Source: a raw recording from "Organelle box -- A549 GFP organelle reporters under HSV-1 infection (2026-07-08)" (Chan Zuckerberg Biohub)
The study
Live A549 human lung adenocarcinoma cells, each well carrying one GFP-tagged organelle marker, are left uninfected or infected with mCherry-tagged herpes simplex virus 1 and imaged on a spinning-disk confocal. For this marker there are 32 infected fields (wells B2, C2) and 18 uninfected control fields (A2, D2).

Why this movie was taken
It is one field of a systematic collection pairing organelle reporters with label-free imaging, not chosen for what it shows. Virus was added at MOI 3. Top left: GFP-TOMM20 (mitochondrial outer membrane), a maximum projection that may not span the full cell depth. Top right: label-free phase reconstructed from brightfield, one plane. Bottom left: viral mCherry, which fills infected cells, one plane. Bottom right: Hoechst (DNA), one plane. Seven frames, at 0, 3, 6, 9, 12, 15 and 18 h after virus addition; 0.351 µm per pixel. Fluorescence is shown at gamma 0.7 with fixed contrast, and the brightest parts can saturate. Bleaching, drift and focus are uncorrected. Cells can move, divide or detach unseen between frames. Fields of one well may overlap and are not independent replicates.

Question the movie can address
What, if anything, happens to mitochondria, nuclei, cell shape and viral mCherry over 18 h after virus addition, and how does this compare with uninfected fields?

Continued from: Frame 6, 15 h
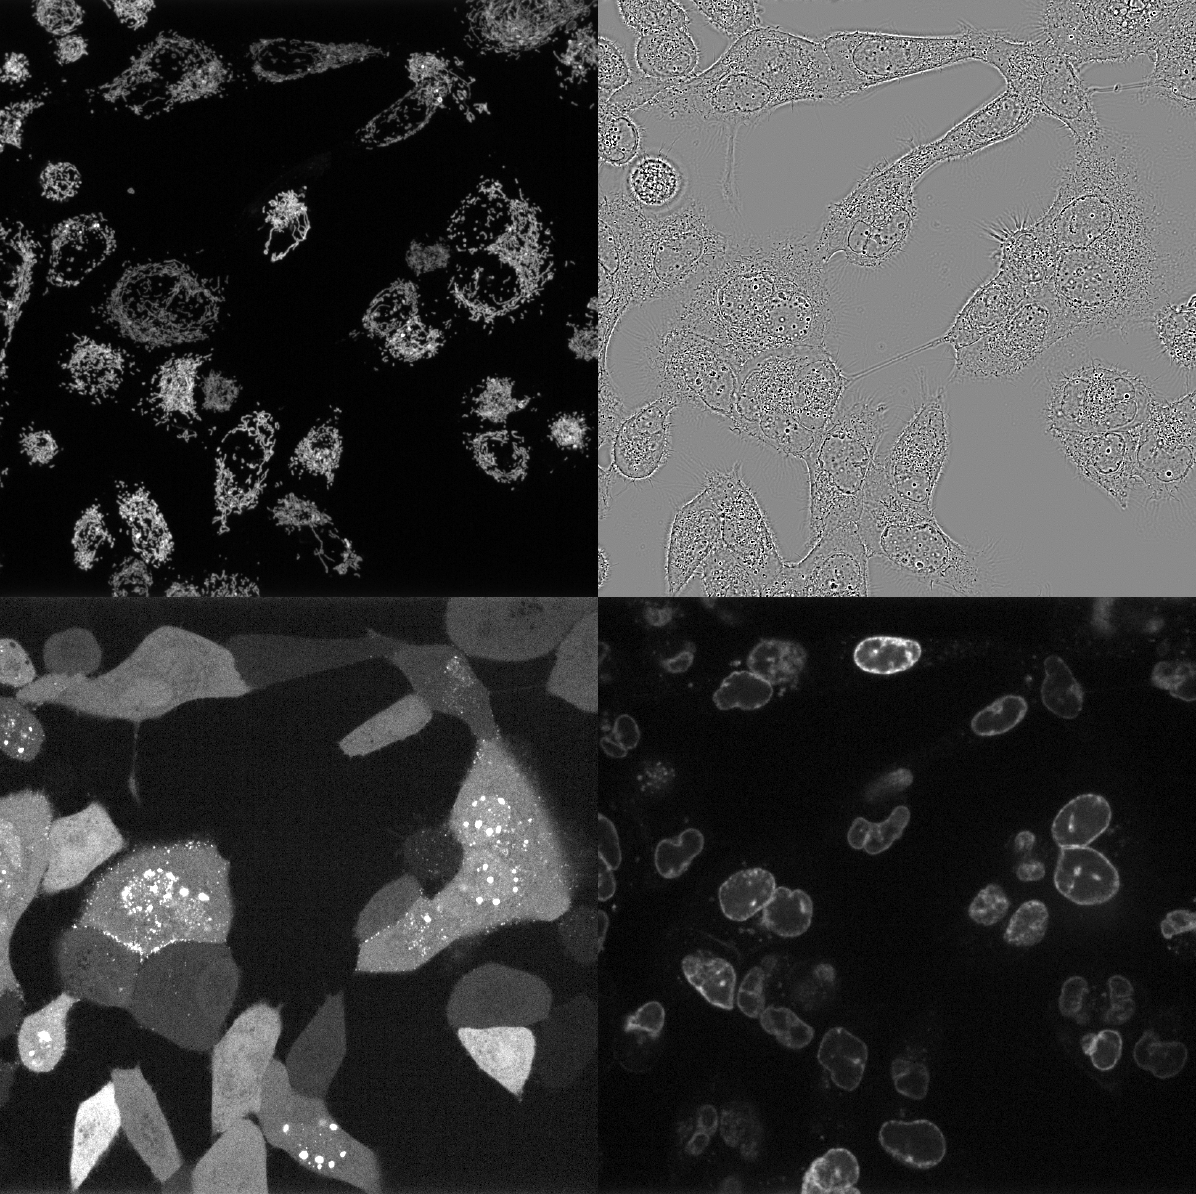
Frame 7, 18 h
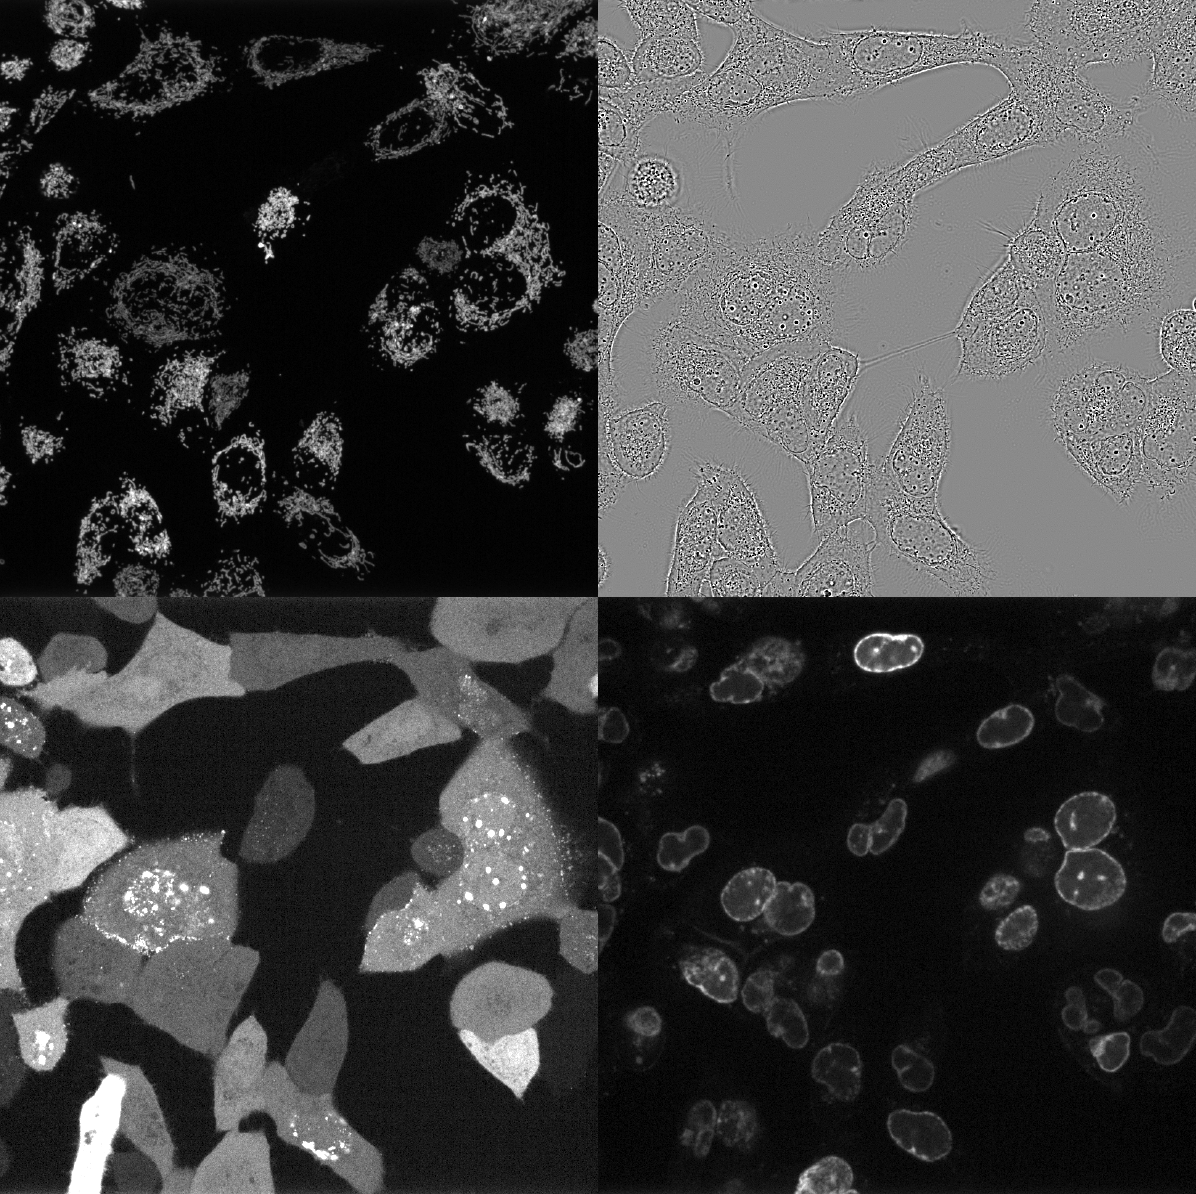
Viral expression is now catching up in the late cells while the earliest areas have reached a plateau. One of the upper-gap pair now carries mCherry throughout, with fine puncta; its partner remains unlabelled, so onset still differs between adjacent cells. The newly positive cell's long mitochondrial loops have drawn into a granular cluster. Virus-driven remodelling could explain this, as could retraction or altered depth.

The line of mCherry puncta between the right syncytium-like area and the dim half of the central pair has become more continuous. This supports late trafficking toward cell contacts, without showing transfer. Over the nucleus below the former lower-gap cell, discrete round bodies have given way to an irregular cluster, perhaps by reorganisation or movement through the plane, so their intranuclear identity is less secure there. The two big right nuclei keep swelling and their bodies stay within the nuclear outlines.

Chromatin is rim-bound in nearly half the measured nuclei, a state almost absent from three uninfected fields at this age, so it can be credited to infection. Mitochondria are granular or perinuclear in several cells, but threads persist, and their fragmentation is only slightly above that of uninfected cells, which keep dense crescents and rings. Most cells remain attached, yet the gaps stay open while uninfected sheets have closed theirs.

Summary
HSV-1 converts the nucleus into a site of viral gene expression and genome replication while the cytoplasm supports assembly and transport. At 0–3 h no mCherry was detectable, although mitochondria were already lengthening. Viral mCherry appeared at 6 h, rose strongly in several cells by 9 h and reached most cells by 12 h; the earliest areas plateaued by 18 h while adjacent cells still differed in stage.

Speckled chromatin gave way to dim interiors with bright rims and clumps, suggestively in one nucleus at 6 h and widely by 15–18 h, probably through expanding replication compartments. Round mCherry bodies gathered within nuclear outlines from 12 h, and puncta lined some cell borders. Mitochondria changed in two phases: longer, better-connected threads at 3–9 h, then shorter, more granular or perinuclear ones from 12 h, without general collapse. The sheet retracted from 6 h, cell-free area rising from 18% to about a third, but most cells remained attached.

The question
This movie, compared with three uninfected fields, answers most of the question. Viral mCherry rises only in infected fields. Rim-bound chromatin reaches 44% of measured nuclei here at 18 h, against 0–2% in controls. Cell shape also diverges: gaps widen from 6 h here, before most cells show mCherry, whereas uninfected sheets narrow them to 0–2% of the field by 18 h. Automated nuclear counts rise 1.3–1.7-fold in the controls but fall slightly here. Mitochondrial lengthening is specific to the infected fields: free ends fall from 38 to 29 per 100 µm at 6 h, while controls stay at 38–41. Late shortening, to 43 against 39–43, barely exceeds controls, so position and pattern differ more than length. Two other infected fields show the same trends, more weakly for chromatin. Limits are that infected and control cells sit in different wells, only three of 18 controls were examined, and TOMM20 cannot show function.

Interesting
1. Probable cell fusion. The left area shared even mCherry across two nuclei by 6 h, and its dim and bright mitochondria merged by 9 h; the right area joined by 9 h and probably gained a third cell by 15 h. Viral fusion proteins could have joined them, though overlap remains possible. Confidence: moderate. Membrane labelling, mixed-colour cells and frequent imaging would test it.

2. Nuclear swelling with round mCherry bodies. The paired right nuclei grew from roughly 590 to 800 µm² in combined outline between 12 and 18 h, with most larger bodies inside. Nuclear volume also rises at 12–16 h in infected Vero cells [PMC6832731], but flattening or focus could mimic it. Confidence: moderate for enlargement, low for the bodies' identity. Three-dimensional imaging, ICP8 and capsid staining, and a viral polymerase inhibitor would test it.

3. Early mitochondrial lengthening. It precedes detectable mCherry and matches elongation reported in other infected cells [PMC11045090]. Confidence: moderate, since well effects remain. Mock-treated wells on the same plate and replication-blocked infection would test it.

4. Puncta at cell borders. mCherry lines contacts with dim neighbours (15–18 h), suggesting directed viral traffic. Confidence: high for the pattern, low for transfer. Faster imaging with capsid and glycoprotein labels, plus gE-deficient virus, would test it.

